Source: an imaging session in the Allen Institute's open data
# Spot cells and grey cells: layer 5 of mouse visual cortex changes its cast with the stimulus

A few small squares blinking on a grey screen look like a feeble stimulus. They cover about 5% of the display, and experimenters use them mainly to find out where a neuron is looking. Yet in this patch of deep visual cortex they raised as much activity as full-screen photographs did. One neuron in five strongly preferred them to a film or to drifting stripes, the classic stimulus for this area.

Scattered among these "spot cells" was a smaller group with the opposite habit. These "grey cells" were busiest when the screen was blank and quietened when a pattern appeared. The few blinking squares suppressed them as deeply as stripes filling the whole screen. So vision did more here than add activity to a resting background: it changed which neurons were active. All measurements below come from one hour in one mouse.

## The tissue and the experiment

Layer 5 is a main output of the primary visual cortex. Its pyramidal neurons gather input from the layers above and from the thalamus. Some send axons to other cortical areas and the striatum, others to the superior colliculus, thalamus and brainstem. Electrode recordings find the fastest-firing excitatory cells of the visual cortex in this layer (Senzai and colleagues, Neuron 2019, PMC6367010).

The mouse was a female of about six and a half months whose excitatory neurons made the calcium indicator GCaMP6s. She was head-fixed, free to run, and had no task. A two-photon microscope from the Allen Institute's V1 Deep Dive project sampled six planes, six times a second, between 434 and 514 µm below the surface. Depth is the only evidence that this is layer 5, and the cells' projection targets are unknown.

Many neurons showed up in several planes, so 668 detected outlines came down to 369 cells, 329 of them in the upper three planes. "Activity" means firing as inferred from calcium, after removing the glow of the surrounding neuropil, the mesh of axons and dendrites. Calcium favours bursts, so a quiet cell may still fire single spikes. Ratios to near-silence are rough: other ways of inferring firing shrink a tenfold difference to three- to fivefold.

The screen showed drifting stripes (gratings), either full-screen or in a 30° patch; bright and dark spots about 9° wide, roughly six at a time; natural pictures; a 30-second film repeated 30 times; and five minutes of plain grey. Spots and pictures changed three times a second, whereas each grating lasted two seconds. Gratings, spots and film each appeared once in each half of the hour.

Compared with shuffled trials, 87% of the cells followed the film, 56% distinguished among full-screen gratings, 47% among pictures and 31% among patch gratings. In 32% the spots revealed a receptive field, the small region of the screen that drives a cell. All but 13 cells passed at least one test, although cells had to be active to be found at all.

## 1. Each kind of stimulus has its own cast

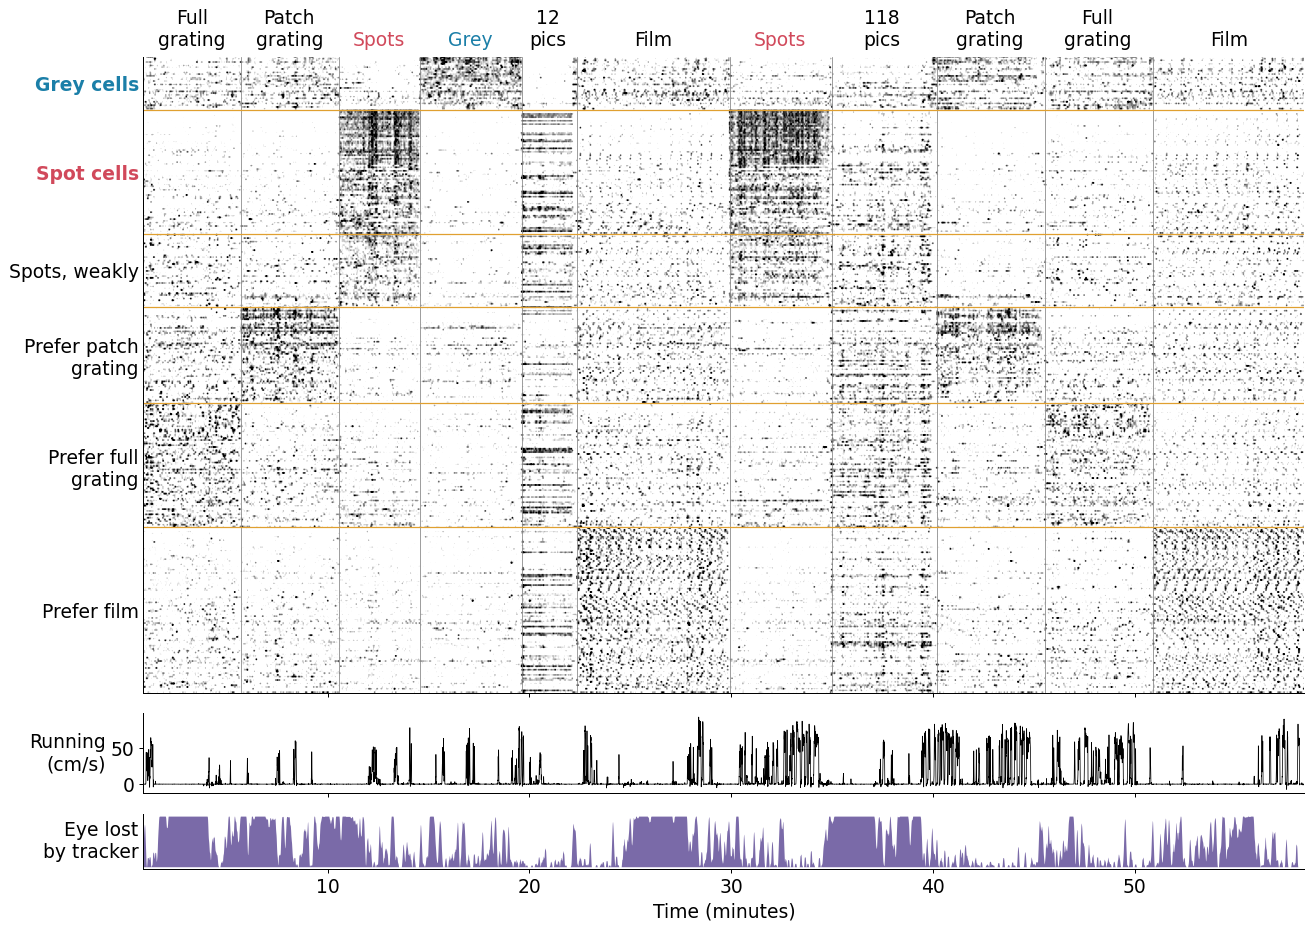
In the figure each row is a neuron, and dark marks are its activity. The rows are grouped by what the cells did in the first 30 minutes, so the right half is an independent test.

The casts returned. Among spots, patch gratings, full gratings and film, 77% of cells had the same favourite in both halves, against 26% expected by chance. A cell's activity under one stimulus predicted its activity under the same stimulus 20 to 45 minutes later, with rank correlations across cells of 0.76 to 0.89. Its activity under spots said little about its activity under gratings or film (−0.25 to 0.01). The pattern held when only motionless periods were counted, so neither running nor slow drift produced it.

The total changed much less than the membership. Mean activity was 2.2 times the grey-screen level under spots, 2.1 to 2.2 times under pictures, 1.5 to 1.7 times under the film, and 1.4 to 1.6 times in the grating blocks, which include brief grey gaps. The two strongest stimuli were the two that switched rapidly, so pace may matter as much as content.

The likely mechanism is selective excitation set against shared inhibition, which lets only the best-driven cells through. The groups named here are the tails of continuous distributions, with no gap to mark them as separate cell types. Spot cells and grey cells were also no more clustered in the tissue than randomly chosen cells.

## 2. A fifth of the cells want spots and largely ignore stripes

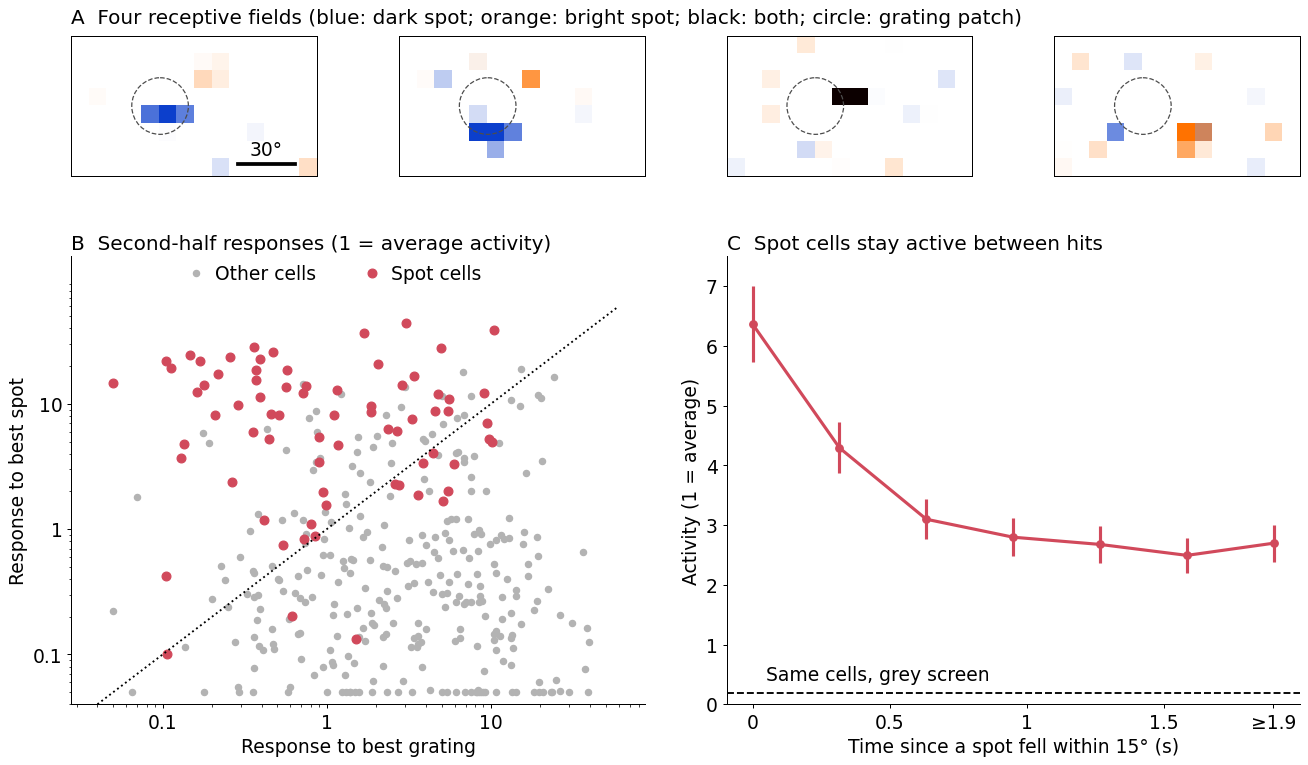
In the first half, 72 cells (20%) were more than twice as active under spots as under either kind of grating or the film. In the second half, 71 of them again preferred spots. As a group they were then ten times as active under spots as under full-screen gratings, 16 times as active as on grey, and three times as active as under pictures.

Such a preference could be trivial if a good spot simply came up more often than a good grating. But the best single spot beat the best single grating in 58 of the 72 cells, on trials not used to choose either, and the median advantage was at least fivefold (panel B, where near-zero responses are drawn at 0.05).

Nor was it only that full-screen stripes are too large. The grating patch was off-centre for this piece of cortex, which rules out a general measure of size tuning. It did, however, cover the receptive field centres of 21 spot cells. Even these responded about ten times more strongly to their best spot than to their best patch grating.

Spot cells were not blind to everything else. Their best natural picture, and their best moment of the film, drew about half to three-fifths of the response to their best spot. Thirty of them showed some tuning for full-screen gratings.

One guess is that these cells want small, abrupt changes, and that long edges or smooth motion recruit enough inhibition to cancel their input. Another is that they want faster or finer stripes than were offered, since the gratings were coarse and drifted at only one cycle per second. Either way, a survey using only these gratings would have scored many strongly visual neurons as unresponsive.

## 3. Their receptive fields are small and scattered, and sit on a broad plateau

Of the 118 cells with a mapped receptive field, 55 were spot cells. The well-defined fields were compact, with typically two spot positions reaching half the peak (panel A). Dark spots were the stronger drive in 62% of the 118 cells, and 28% answered both dark and bright spots at their best position.

The fields formed an orderly map only on average. Their centres moved by roughly 30° from one side of the imaged area to the other. But close neighbours, within about 40 µm of each other across the cortical surface, had centres a median 15° apart. That is not measurement error, because the same cell's centre moved by only 3° between the two spot blocks. Nor was it eye movement between states, since fields shifted by less than 1° on average when the mouse ran. Adjacent layer 5 cells therefore often watch different spots, presumably because each selects a few strong inputs from a much wider pool.

The surprise came when the spots missed. After two seconds or so with no spot within 15° of its centre, a mapped spot cell kept some 40% of the activity it had just after a nearby spot (panel C). This plateau is 14 times the grey level in the figure, though only about twice the grey level if just the distinct calcium transients are counted. It appeared in nearly all 55 cells and persisted when the mouse sat still. Lingering calcium is an unlikely cause: when the first spot block ended, activity dropped to a third of the plateau or less within a second.

The distant drive cared little about position. A cell's map repeated well between blocks within 15° of its centre (correlation 0.75), but only weakly at 15–30° (0.18) and 30–45° (0.09). Yet the spots were never far away: during the plateau the nearest was typically 20° from the centre. The plateau could therefore be a wide, weak fringe of the receptive field, or a general signal that things are blinking. Horizontal connections among spot cells could supply either, as could feedback from higher visual areas. Both are guesses.

## 4. Grey cells work when the others rest

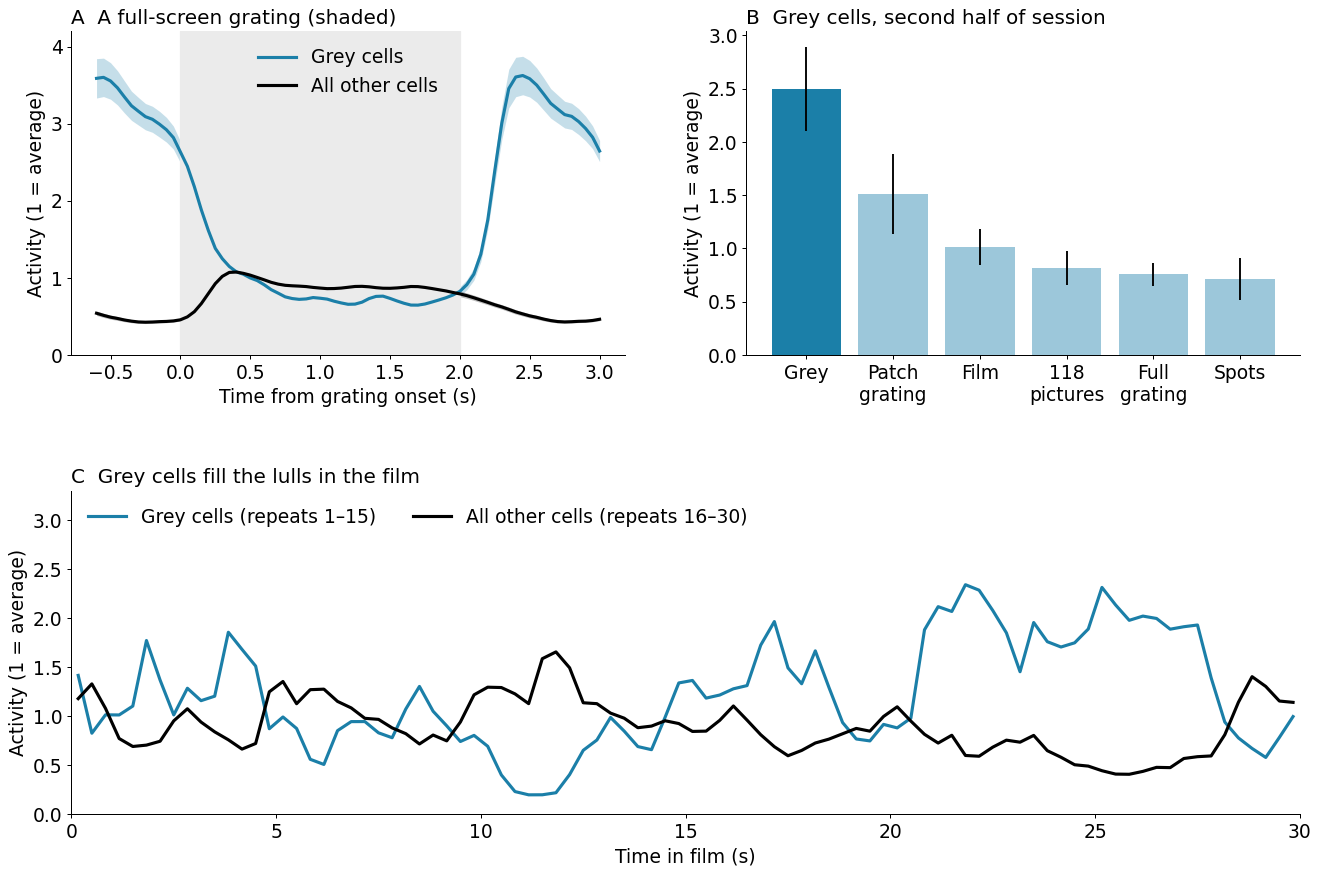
Thirty-one cells (8%) were at least one and a half times as active on grey as during the first half's stimuli. On grey they averaged eight times the activity of the other cells and supplied 42% of the total, or about 30% in later grey pauses that played no part in choosing them. Much of the "spontaneous activity" visible in this layer was thus the work of a small minority.

The second half confirmed their habit. Relative to those pauses, their activity fell to 61% under patch gratings, 41% under the film, 33% under pictures, 30% under full-screen gratings and 28% under spots (panel B). The deepest suppression came earlier, when a rapid loop of 12 pictures cut them to about 5% of their grey level. A full-screen grating did most of its suppressing within 0.3 seconds. The cells were back at full strength about 0.4 seconds after it ended (panel A).

The film showed that this is a graded signal. Thirty of the 31 cells followed the film reliably, and as a group they traced a mirror image of the other neurons, rising in the lulls and falling at the peaks (panel C). The correlation between the two time courses, taken from separate repeats, was −0.82, though only about −0.3 for a typical single grey cell.

Removing too much neuropil glow can manufacture suppression. A lighter correction left the mirror image intact (−0.79), but with none it largely disappeared. Even uncorrected, however, 21 of the 31 cells were dimmer under spots than on grey, while the tissue around them grew brighter.

Cells suppressed by contrast are known from other work, classically as 1–5% of visual neurons. In mouse visual cortex the behaviour is common among VIP interneurons and was reported to be rare in excitatory lines (Millman and colleagues, eLife 2020, PMC7591255). The 8% here rests on a different criterion and falls to about 6% with the lighter correction, so it need not conflict.

The probable mechanism is a steady drive, intrinsic or synaptic, that is overridden by inhibition whenever the surrounding cortex is visually engaged. That would explain why sparse spots, which excite the population strongly, suppress so well. Yet on film repeats when the other cells happened to be more active than usual, grey cells were not less active (correlation +0.13 in the still mouse). Shared arousal could mask local inhibition, or the suppression may come from other layers or the thalamus.

## 5. Running amplifies whichever cast is on stage

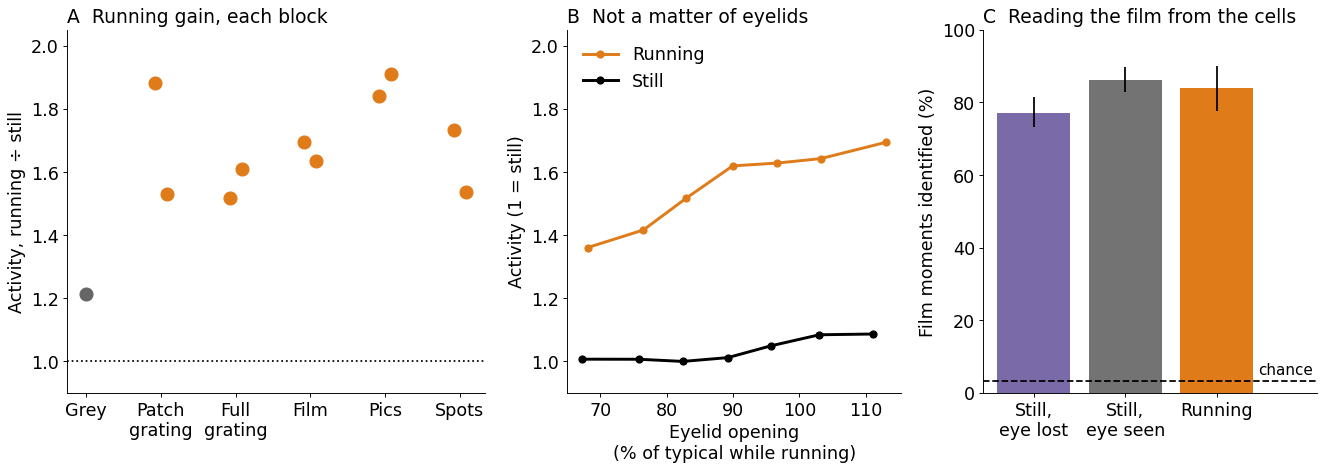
The mouse ran for 20% of the session, in short bouts at a median 38 cm/s. In all ten stimulus blocks, running raised mean activity 1.5- to 1.9-fold (panel A). The rise took just over a second, about as long as she took to reach speed. It grew with speed up to 30–45 cm/s and no further.

On grey the gain was only 1.2-fold, and cells disagreed: 60 rose and 50 fell. Under stimuli, 66 to 148 cells rose in each block and only 11 to 36 fell. Running multiplied the spot cells' activity by 1.7 to 1.9 under spots, and by about as much under the gratings and film that drove them weakly, but by only 1.1 on grey. A pattern was not strictly required, however, because grey cells gained 1.3- to 1.5-fold on the blank screen.

Running also widened the pupil by 28% and the eyelids by 24%, so the gain might have been a matter of more light. It mostly was not. In the still mouse, activity rose by less than 10% from the narrowest to the widest lid opening, and at every opening running added far more (panel B). At the same large pupil size, activity was 1.1 times the still average when she sat and 1.6 times when she ran. Brain movement is also a poor explanation, since it should have been as large on grey as under stimuli.

In upper layers, running is known to boost excitatory cells much less in darkness than during gratings, but a grey screen there allowed nearly the full effect (Pakan and colleagues, eLife 2016, PMC5030095). The weak gain on grey here, from about 40 seconds of running, is therefore a different result, and darkness was not tested. A plausible cause of the gain is a neuromodulatory or thalamic signal that strengthens the drive a cell already has.

## 6. The code survives narrowed eyes

This mouse apparently spent much of the hour with her lids partly lowered. The eye tracker lost the eye in 45% of video frames, for up to two minutes at a stretch, though it still located the pupil in half of those frames. It failed during 55% of her still time but only 7% of her running time. Narrowing preceded the losses: the eye went missing for about 40% of the following second after the narrowest tenth of lid openings, and for 6% after the widest. Whether she was drowsy or squinting cannot be told.

Layer 5 kept seeing. The pattern of activity in a third of a second identified the moment of the film, to within one such step, 86% of the time when she was still with the eye visible. With the eye lost it still succeeded 77% of the time, against 3% by chance (panel C). Mean activity during the film was unchanged, but responses were blunter. Cells gave 16% less at their favourite moments and slightly more at their poorest ones. Responses to spots in the receptive field fell by 27%. Partial covering of the pupil and lower arousal could each do this.

Running brought roughly half as much activity again, lifting weak responses as well as strong ones, yet accuracy stayed at 84%. Whether it sharpened the code is unsettled, because she ran for only two minutes of film. With the states equally sampled, running ranged from about 4 percentage points worse to 13 better, depending on how firing was inferred and read out. A large survey found better decoding during running (Christensen and Pillow, Nature Communications 2022, PMC8967903).

## 7. Left alone, the cells share little

On grey, with the mouse still, the second-by-second correlation between two cells averaged only 0.003, or 0.013 with the lighter neuropil correction. These are probably underestimates, since imaging noise dilutes correlations and the correction removes some shared signal. No large assembly dominated. The strongest shared pattern held 3% of the variance, compared with just under 2% in shuffled data.

During the film, fluctuations around each cell's usual response were also mostly private. The mean correlation was 0.014, and 0.006 when the mouse was still. The strongest shared fluctuation tracked running (correlation 0.74). Cells that liked the same film moments did fluctuate together more, at 0.05 against 0.006 for cells with opposed preferences, even when preference and fluctuation came from different repeats.

Among the 74 cells most active on grey, some faint partnerships were real. Pairs that varied together on grey tended to vary together around their film responses too, with a correlation of 0.27 between the two sets of pairings. Their resemblance to shared film preferences was much weaker, at 0.09, where shuffles reached 0.04. Resting activity thus only faintly echoed the responses to this one film. It may instead reflect common inputs that keep fluctuating whether or not there is anything to see.

## What this adds up to

In this mouse, the screen decided which layer 5 neurons were active, and locomotion scaled their activity up. A downstream target listening to spot cells could learn that small things were appearing, and where. One listening to grey cells could learn, within a few tenths of a second, that the screen had gone blank.

It is tempting to suppose that spot cells project to the superior colliculus, which orients animals toward small objects. Nothing in this session tests that. Labelling these cells by their targets, and offering them faster and smaller gratings, would show whether the casts are distinct output channels or the extremes of one varied population.

